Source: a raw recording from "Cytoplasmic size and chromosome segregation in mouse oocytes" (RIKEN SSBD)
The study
The authors artificially halve or double the cytoplasm of mouse oocytes, film controls alongside, and test whether cytoplasmic size affects the acentrosomal spindle and chromosome segregation in meiosis I.

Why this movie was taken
It is one recording of many, collected to compare oocytes of different cytoplasmic size. Whether this oocyte is halved, doubled or control was not recorded, and nor was its stage at the first frame. Confocal. Left panel: fluorescence, a maximum projection of 11 planes 4 µm apart; green (EGFP) is probably spindle microtubules and magenta (mCherry) probably chromosomes, both inferred because the archive names no markers. Right panel: transmitted light, middle plane only. Field 53 µm, 0.119 µm per pixel, so the oocyte can extend beyond the frame. 200 frames, about 4.87 min apart, 0 to 968.7 min; 24 are missing and black. Whole-field jumps are probably the microscope re-centring on the chromosomes. Images are smoothed (gamma 0.8) with one fixed contrast per channel, so a weak channel may show mostly background; bleaching is uncorrected. The recording was not chosen for what it shows and may be uneventful.

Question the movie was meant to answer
How do the spindle and chromosomes of this oocyte behave over time during meiosis I, for comparison with oocytes of other cytoplasmic sizes?

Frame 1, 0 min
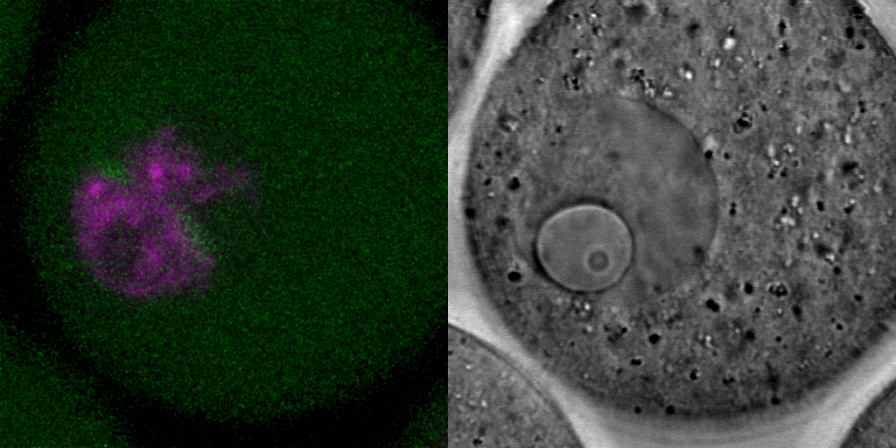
This is a mouse oocyte, most likely still in prophase I arrest or just leaving it. Its large nucleus, the germinal vesicle, has a smooth boundary that excludes the granular cytoplasm, and it holds one round nucleolus with a small vacuole. Probable chromatin (mCherry) wraps the nucleolus and sends strands into the nucleoplasm, with a few bright foci that may be heterochromatin; separate condensed bivalents are not visible. Probable microtubule signal (EGFP) is mostly diffuse, with faint patches beside the chromatin that may be early microtubule organising centres or just background. No spindle exists.

In other mouse oocytes, CDK1 activation breaks down the nuclear envelope. Without centrioles, microtubules then grow around the chromosomes and from many organising centres, and motors sort them into a bipolar spindle. Bivalents align, and once the spindle assembly checkpoint is satisfied, APC/C triggers anaphase and the spindle, moved to the cortex by actin, extrudes a small polar body.

The experiment asks whether cytoplasmic volume changes this: more cytoplasm supplies more spindle material but may dilute nuclear factors and checkpoint signals. The visible curvature suggests a diameter near 55 µm, smaller than a typical full-grown oocyte, so it may be a halved cell, though this plane may miss the equator.

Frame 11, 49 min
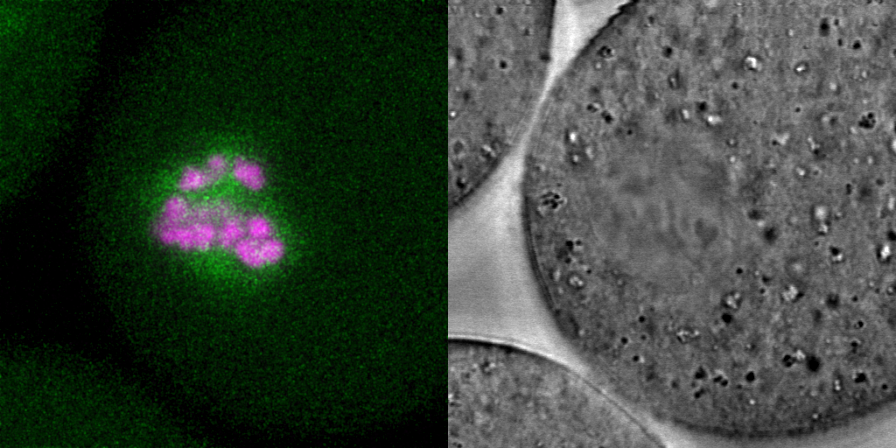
The oocyte has resumed meiosis: its nuclear envelope broke down between 10 and 15 min, fixing the start of this meiosis I. The smooth nuclear boundary and nucleolus, both intact at 10 min, are gone by the next frame. Granules still largely avoid the former nuclear region, so the contents have not fully mixed.

Chromatin drew together abruptly at breakdown, then by 49 min resolved into compact bodies, probably condensed bivalents. Probable microtubules lagged: EGFP was still diffuse at 15 min, gathered beside the chromatin by 34 min, and now surrounds and threads between chromosomes. This fits chromatin-driven nucleation, with organising centres perhaps contributing. Some chromosomes now sit apart from the main group with microtubules between them; in other mouse oocytes, chromosomes likewise move to the surface of an early microtubule ball. No bipolar axis has formed.

The fuller outline now fits a circle about 54 µm across, still compatible with a halved cell.

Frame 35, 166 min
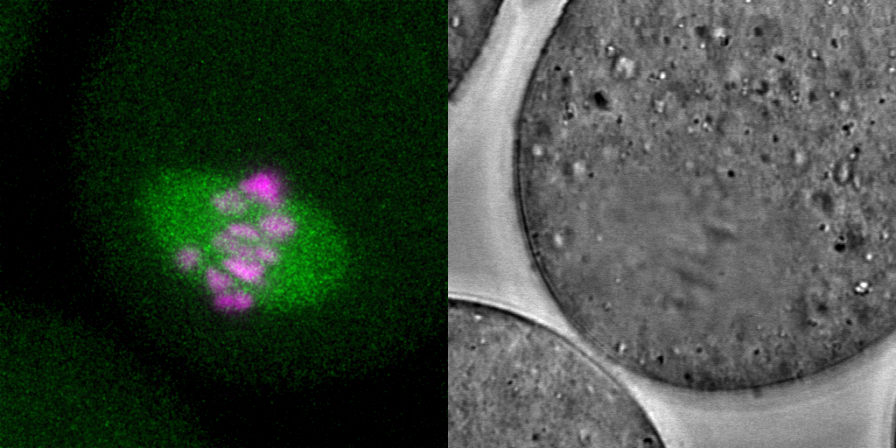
The oocyte has turned its microtubule mass into a bipolar spindle, about 150 min after nuclear envelope breakdown, and its chromosomes are congressing. At 68 min the bivalents lay scattered, many at the edge of the EGFP mass. By 88 min that mass was lengthening, though chromosomes still lay along it. By 127 min they formed a ring around a microtubule-filled centre, resembling the prometaphase belt known from other mouse oocytes. EGFP then extended on both sides, and by 166 min forms a broad barrel about 28 µm long. Plus-end-directed motors such as kinesin-5 probably drive this sorting.

Chromosomes now crowd a loose equatorial band. Several look elongated along the spindle axis, as expected if kinetochores or lateral contacts pull homologues toward opposite poles, but at least one remains off the band, so alignment is incomplete. There is no anaphase, and no clear migration to the cortex, although the axis has tilted. Granules remain excluded around the spindle.

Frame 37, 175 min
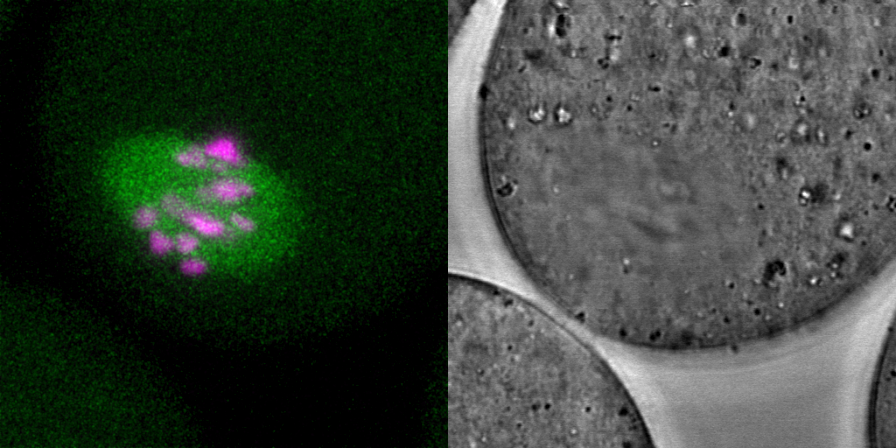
The oocyte remains in prometaphase I. Its spindle holds its shape while the chromosomes keep adjusting within it, and over these 9 min they do not settle into a tighter plate. The barrel of probable microtubules stays about 27 µm long with broad poles, and it keeps its place relative to the nearby cortex, so there is no sign of migration.

The crowded centre of the band has opened into more distinct bodies. One central bivalent is clearly stretched along the spindle axis, as expected if its homologues are pulled toward opposite poles. A small chromosome now stands apart on one side of the band, and the earlier straggler remains off it on the other. Unstable kinetochore attachments being made and corrected probably drive this shuffling, although a slight roll of the spindle could also separate overlapping chromosomes in projection. No homologues have separated into two sets, so anaphase has not begun.

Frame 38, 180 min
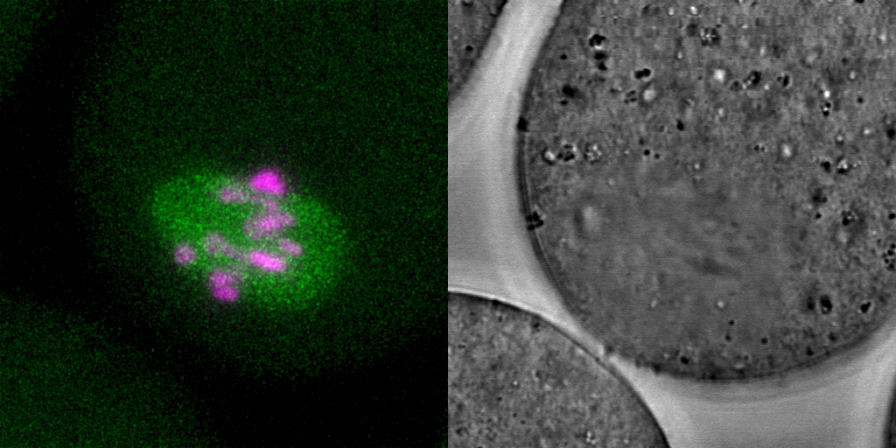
The oocyte is still in prometaphase I, and its chromosomes are moving within a spindle that itself changes little. Relative to the cell edge and nearby granules, the spindle shifts by no more than about a micrometre, so the large displacement is probably the microscope re-centring, not migration to the cortex. Probable microtubules still form a broad barrel about 26 µm long, suggesting its overall length is holding.

Compared with its neighbours, the bright, stretched central bivalent appears to have moved 2 to 3 µm toward one pole while staying elongated along the axis. If it is the same body, an imbalance of pull on its two homologues could explain this. At one edge of the belt, separate bodies have drawn together into a compact cluster, while the outlying chromosome nearby stays off the band.

Chromosomes therefore move in both directions without net tightening of the plate, consistent with attachments still being corrected. Projection could exaggerate the clustering. Anaphase has not begun.

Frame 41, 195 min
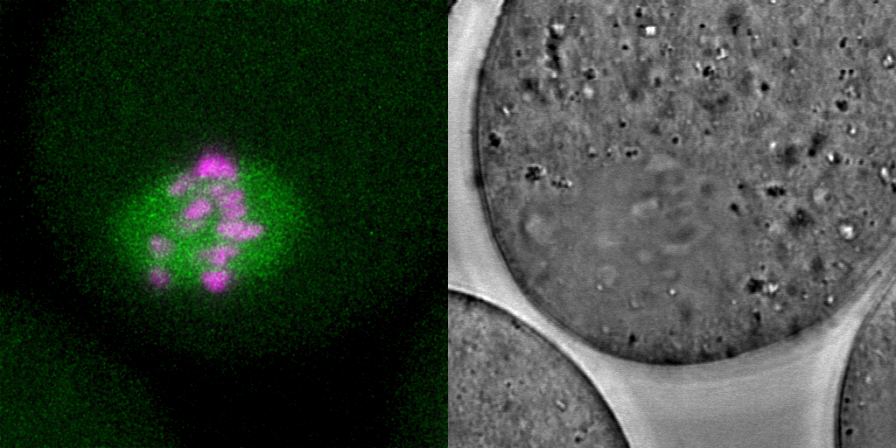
The oocyte is still in prometaphase I, and its spindle is turning as a unit while the chromosomes stay incompletely aligned. Over 15 min the barrel of probable microtubules and the chromosome belt swing together by roughly 20°, in the same direction, so the belt stays nearly perpendicular to the spindle axis. The spindle centre keeps its distance from the cortex, which argues for reorientation rather than migration. Cytoplasmic forces may turn the spindle, but a roll of the whole oocyte is possible, since nearby granules also shift. The barrel looks shorter, about 23 µm, probably because tilt foreshortens it.

Within the belt, bivalents now appear as more separate bodies, and some remain stretched along the axis. Two chromosomes lie clearly toward one pole: probably the earlier straggler and a neighbour that was nearer the belt. Their persistence suggests attachments not yet balanced between poles, though tilt could exaggerate the gap. Homologues have not separated into two sets.

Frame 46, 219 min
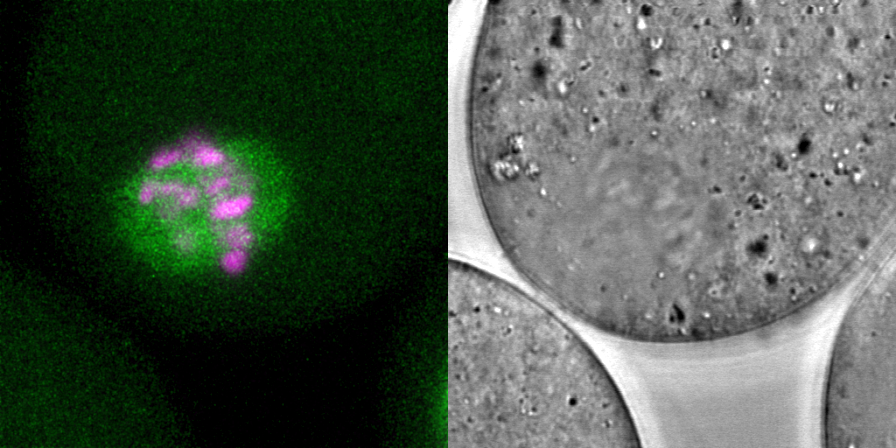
The oocyte stays in prometaphase I, and its spindle is probably tipping toward the line of view, which exposes the chromosome belt as a ring. By 200 min the bivalents outline an open loop around a microtubule-filled centre, while the EGFP mass becomes rounder, with its visible length falling from about 23 to 21 µm at similar width. True shortening is possible, but the opening of the belt favours tilt. This revises the last note: the two chromosomes placed toward one pole join the loop at 200 min, so they may have been part of the tilted belt and not unaligned stragglers.

Between 214 and 219 min the loop becomes lopsided, with one side faint and several bivalents crowded opposite. Further rotation, chromosome movement or loss of depth coverage could explain this. A dark granule cluster slides several micrometres to the cortex, consistent with cytoplasmic flow or whole-cell roll. The spindle centre keeps its in-plane distance from the cortex, so migration is not evident. No two separating sets of homologues appear.

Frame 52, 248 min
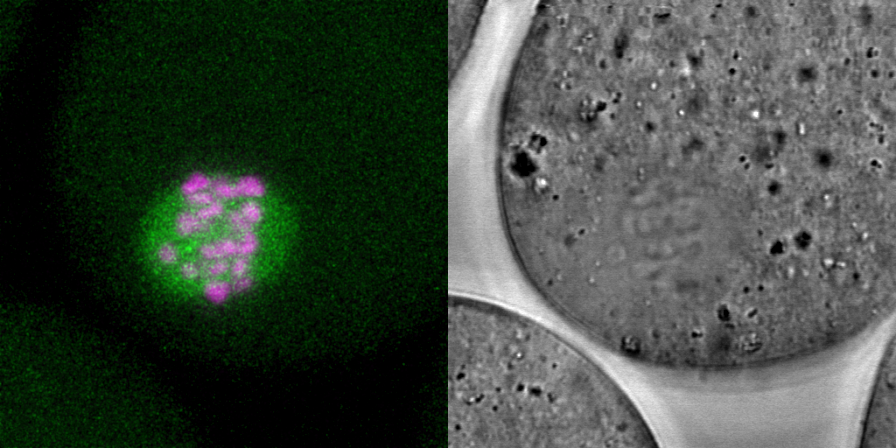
The oocyte is still in prometaphase I about 235 min after envelope breakdown, and its spindle continues to roll and tip while the bivalents remain spread through a broad belt. The barrel of probable microtubules reads about 23 µm long at 224 to 229 min, with the belt narrower, then only 17 to 19 µm from 239 min as the belt widens. The quick recovery of length supports changing tilt over steady shortening, so the earlier rounding was not a one-way tip.

The spindle axis swings by nearly 40° between 229 and 243 min and then partly back, with the belt turning in the same sense. Granules at the nearby cortex slide about 6 µm in that rotational sense too. Whole-cell roll or cytoplasmic flow carrying the spindle therefore seems likelier than the spindle turning independently. Its in-plane distance from the cortex changes little, so migration is not evident.

Bivalents now appear as more evenly spread, separate bodies, so the lopsidedness at 219 min was temporary and probably a viewing effect. Several still lie stretched roughly along the spindle axis, consistent with bipolar pulling, but no homologue sets have separated.

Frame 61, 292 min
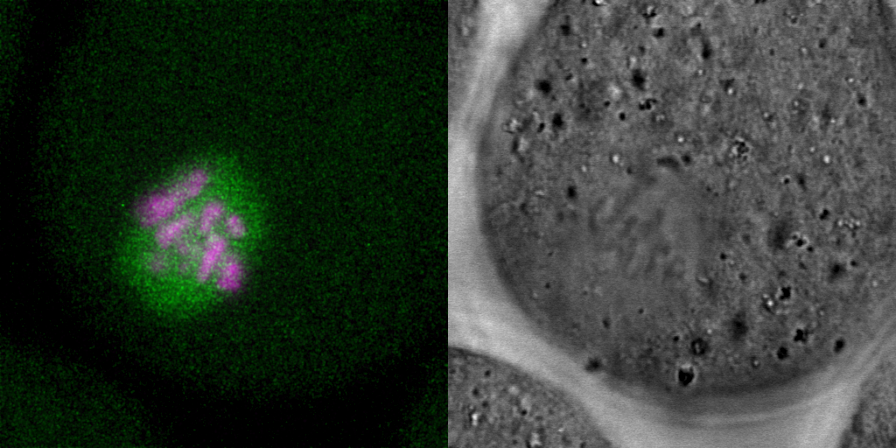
The oocyte is still in prometaphase or early metaphase I, about 280 min after envelope breakdown, and its spindle is reorienting strongly while its bivalents stay within a broad belt. The barrel of probable microtubules lengthens in view from about 19 µm at 263 min to 22 or 23 µm at 273 to 282 min as the belt narrows, again fitting a change of tilt. Its axis then keeps swinging, by roughly 50° overall from 263 to 292 min.

A granule cluster slides several micrometres along the nearby cortex in the opposite rotational sense. This weakens my earlier preference for whole-cell roll; the spindle probably turns partly on its own, perhaps through actin or cytoplasmic flow.

Several bivalents now appear as rods parallel to the axis, consistent with homologues under bipolar tension, but no two sets separate. In-plane distance to the cortex barely changes. The cell edge blurs by 282 min, so the imaged plane may have changed depth, and migration in depth cannot be excluded.

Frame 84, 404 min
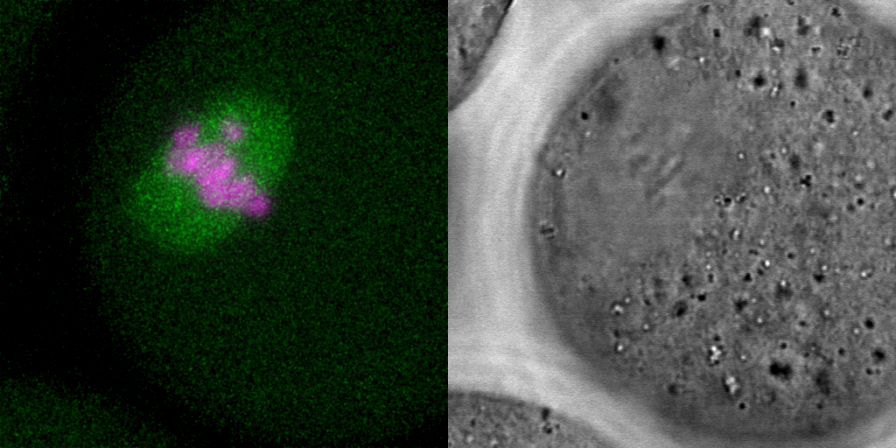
The oocyte's bivalents first assemble into the best metaphase plate so far, and then some repeatedly leave it and return. From the broad belt at 292 to 312 min they gather by 350 min into a band 6 to 7 µm deep across the middle of the spindle. Transmitted light shows them as parallel rods along the axis, consistent with homologues pulled toward opposite poles. The plate then bends by 365 min, and one body juts toward a pole at 385 min. By 389 to 399 min the band is 6 to 7 µm deep again, but two bodies lie off it at 404 min. Attachments are probably still being corrected, although tilt could exaggerate the offsets.

The spindle, still about 23 µm long, swings roughly 70° between 385 and 404 min. The cell outline also shifts, so whole-cell roll may contribute. The spindle centre stays about 14 to 16 µm from the nearby cortex, within its earlier range, so migration is not evident even though the cytoplasm between them is poorer in granules. About 390 min after envelope breakdown, no homologue sets have separated.

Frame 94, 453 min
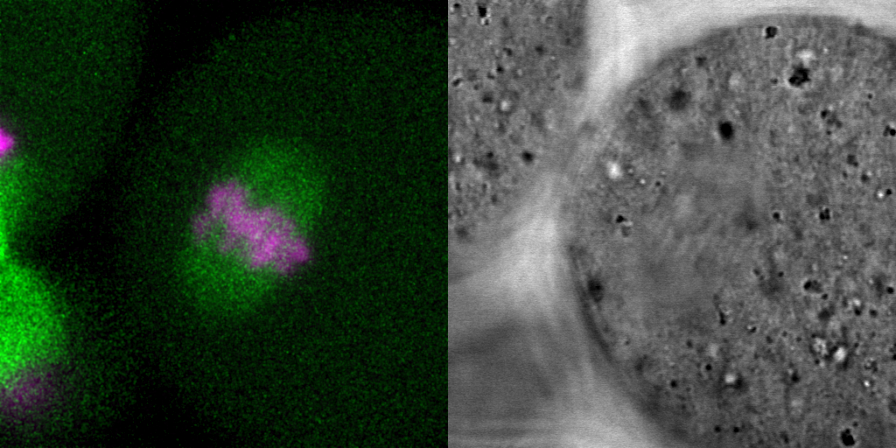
The oocyte gathers its bivalents back into a compact metaphase plate, about 440 min after envelope breakdown. At 414 min the bivalents are spread over about 13 µm along the spindle axis, with one body jutting toward each pole. By 438 min the spread is near 10 µm, and by 443 to 453 min no clear straggler remains and the band is 7 to 8 µm deep. The stragglers at 404 min were therefore probably recoverable, with attachments being corrected, although tilt may contribute. No homologue sets separate, so the checkpoint probably still restrains APC/C.

The spindle holds about 22 to 24 µm while its axis swings by 40 to 50° one way and then back. Its centre stays 13 to 16 µm from the cortex, so no migration is evident.

A neighbouring oocyte is now partly in view, with bright chromosomes and an EGFP-rich spindle. Beside it lies a separate, rounded, EGFP-rich body with its own blurred mCherry signal. This body is only about 20 µm across, far smaller than the 55 µm oocytes, so it is probably a polar body. If the neighbour made it, that cell has passed anaphase I before this one, though its start time is unknown.

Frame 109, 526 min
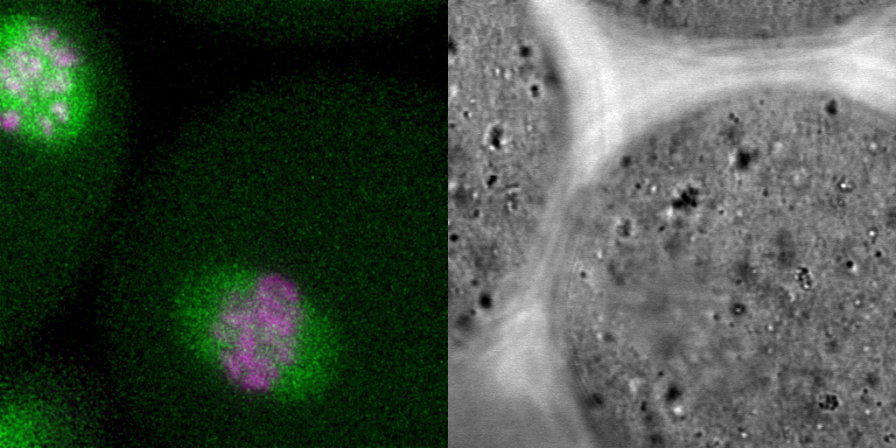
The oocyte regains a compact metaphase plate, about 490 min after envelope breakdown, but does not visibly enter anaphase. At 467 min several bivalents project toward both poles. By 477 min one clear outlier remains, and by 501 min nearly all lie in a band about 7 µm deep and 15 µm wide. The band holds that depth until 521 min, about as compact as the best plates at 355 and 394 min. This suggests most attachments are now balanced between poles.

The spindle, still 21 to 22 µm long, then swings roughly 65° between 501 and 526 min, more than half of it in the last 5 min. The plate broadens abruptly to 9 to 10 µm with a paler middle. Tilt probably exposes the plate's face, though early homologue separation could look similar; no clean gap divides two sets. The spindle centre remains 16 to 17 µm from the nearby cortex, so migration is not evident.

The neighbouring oocyte now shows many separate chromosomes within an EGFP-rich mass. This could be a meiosis II spindle viewed end-on, and a small EGFP-rich body again lies in the gap between the oocytes, as a polar body might. A meiosis I spindle is still possible.

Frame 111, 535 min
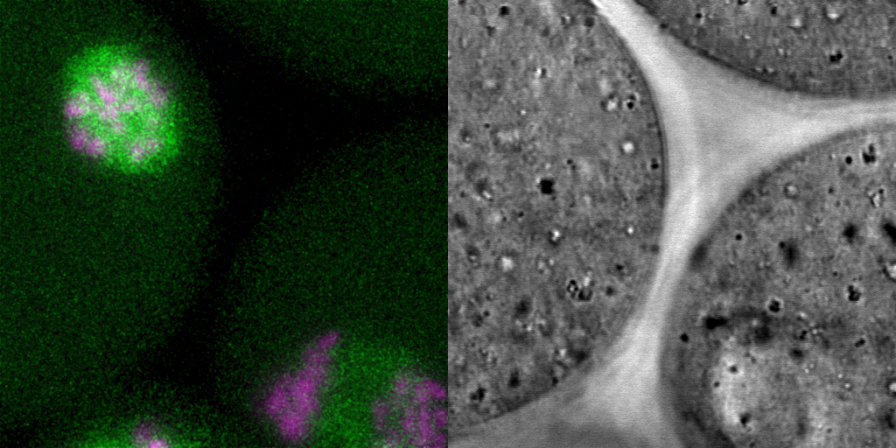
The oocyte has entered anaphase I, about 515 min after envelope breakdown. By 531 min its chromosomes form two sets roughly 12 µm apart, with no obvious laggard between them. By 535 min the gap is at least 13 µm, although the inner set now runs out of view. Checkpoint release has probably let APC/C activate separase, which cuts the cohesin along the chromosome arms and frees the homologues. The broadened plate with a paler middle at 526 min may therefore have been early separation, not just tilt as I favoured.

EGFP persists between the sets, consistent with a midzone that could push the poles apart. Granules line the clear spindle zone, now sharply visible, though refocusing may contribute.

Anaphase has started without full migration: at 531 min the spindle centre is still about 17 µm from the nearest cortex. The axis points toward that cortex, and the outer set closes from about 11 to 8 µm in 5 min. Spindle elongation could do this, but in other mouse oocytes falling CDK1 activity at anaphase also triggers an actin-driven push of the whole spindle into the cortex (PMC6168559). No polar body or furrow is visible. The neighbour shows no such separation.

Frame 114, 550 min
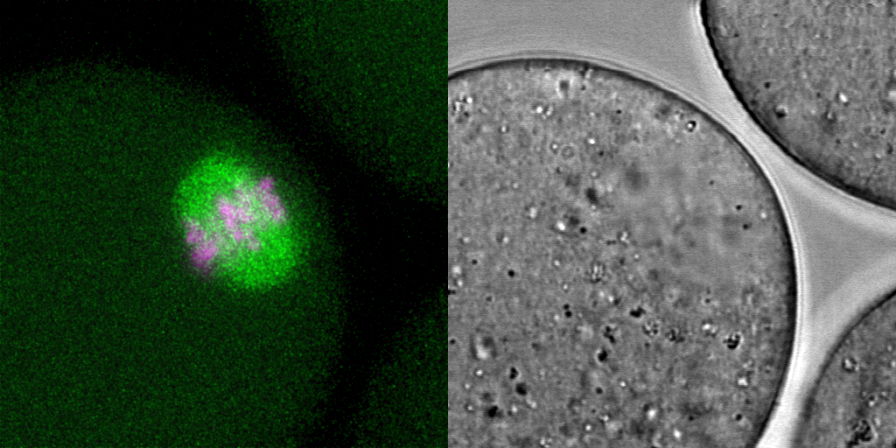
The view has moved to the neighbouring oocyte, so the spindle centred at 550 min is not the one that entered anaphase, and this cell's time since envelope breakdown is unknown. At 540 min, just before leaving view, the original oocyte was still in anaphase I: its chromosome sets were roughly 16 to 18 µm apart with EGFP between them, and the outer set lay only about 5 µm from the cortex. The midpoint between the sets had also moved to about 13 µm from it, so the whole spindle probably travelled outward as well as elongating. Polar body extrusion would be expected next but was not seen.

The neighbour is probably in metaphase. Its rounded EGFP mass at 535 min opens by 545 min into a barrel now about 19 µm long, with chromosomes in a central belt 6 to 7 µm deep. A spindle turning from nearly end-on explains this better than assembly within 10 min. The spindle lies nearly parallel to the cortex, its centre about 10 µm away throughout. A small EGFP-rich body with its own chromosomes, only about 20 µm across, lies in the gap between the oocytes until 545 min, some 40 µm from this spindle. It is probably a polar body, which would put the neighbour in meiosis II if it is the source.

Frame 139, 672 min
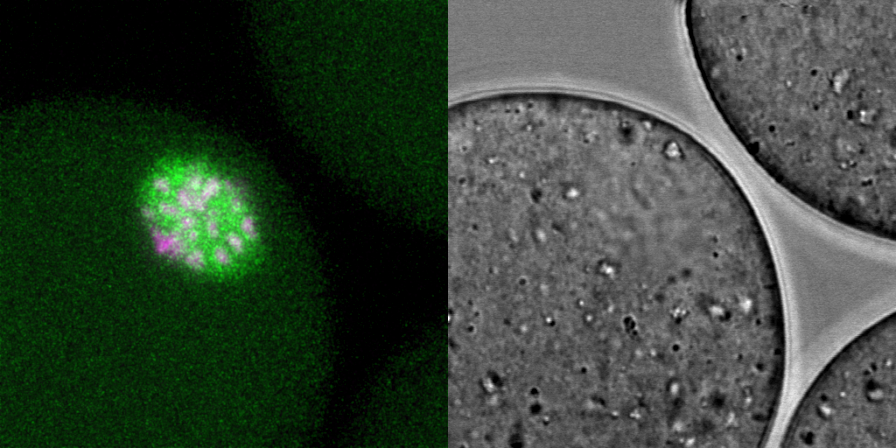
The neighbouring oocyte stays in probable metaphase for these 120 min, and its spindle turns back toward an end-on view. The EGFP barrel, about 19 µm long at 550 min, is already shorter by 570 min and then stays rounded, about 15 to 16 µm across. As it does, the central belt opens into many separate chromosomes spread across the microtubule mass, as a plate seen nearly face-on should appear. Their mottled bodies also show in the granule-free zone in transmitted light. Loss of alignment along a shortened spindle could look similar, but the same rounded view preceded the barrel at 550 min, so reorientation is likelier.

One mCherry-rich clump persists at the plate's rim, perhaps overlapping or poorly aligned chromosomes. The spindle centre remains about 11 µm from the nearest cortex, so no migration is evident in this plane. No two sets or polar body appear. Metaphase II arrest, held by APC/C inhibition in other mouse oocytes, would fit this stability, but so would prolonged metaphase I.

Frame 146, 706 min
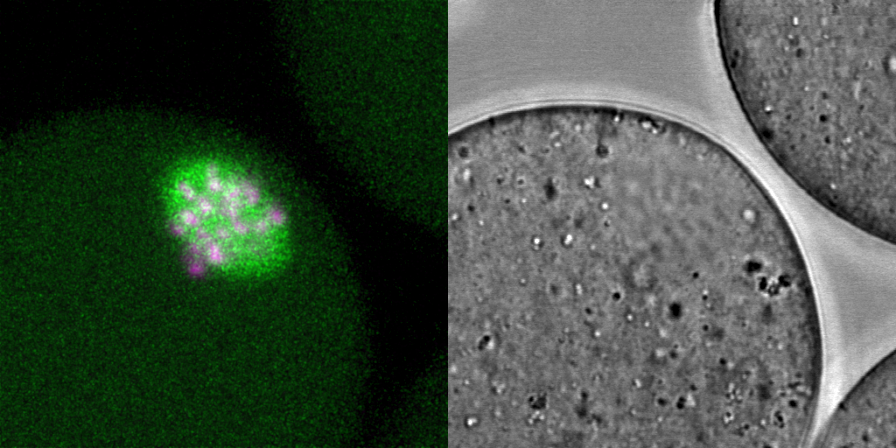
The neighbouring oocyte remains in probable metaphase, and its spindle rocks slightly around a nearly end-on view without beginning anaphase. At 681 min the plate looks most face-on: roughly 15 to 20 chromosomes appear as separate bodies, several around the rim of the EGFP mass. That number cannot settle the stage, because a mouse oocyte has 20 bivalents in metaphase I and 20 sister-chromatid pairs in metaphase II.

By 696 min microtubules reach past the chromosomes on one side and the visible length rises to about 20 µm, but the rounder form returns at 701 min. A brief tilt or a changed focal depth explains this better than spindle growth.

The rim clump sometimes resolves into two bodies, so overlap contributed. One chromosome lies just outside the main EGFP mass by 706 min, perhaps weakly attached or simply displaced in depth. The spindle centre stays about 11 µm from the cortex, and no polar body appears.

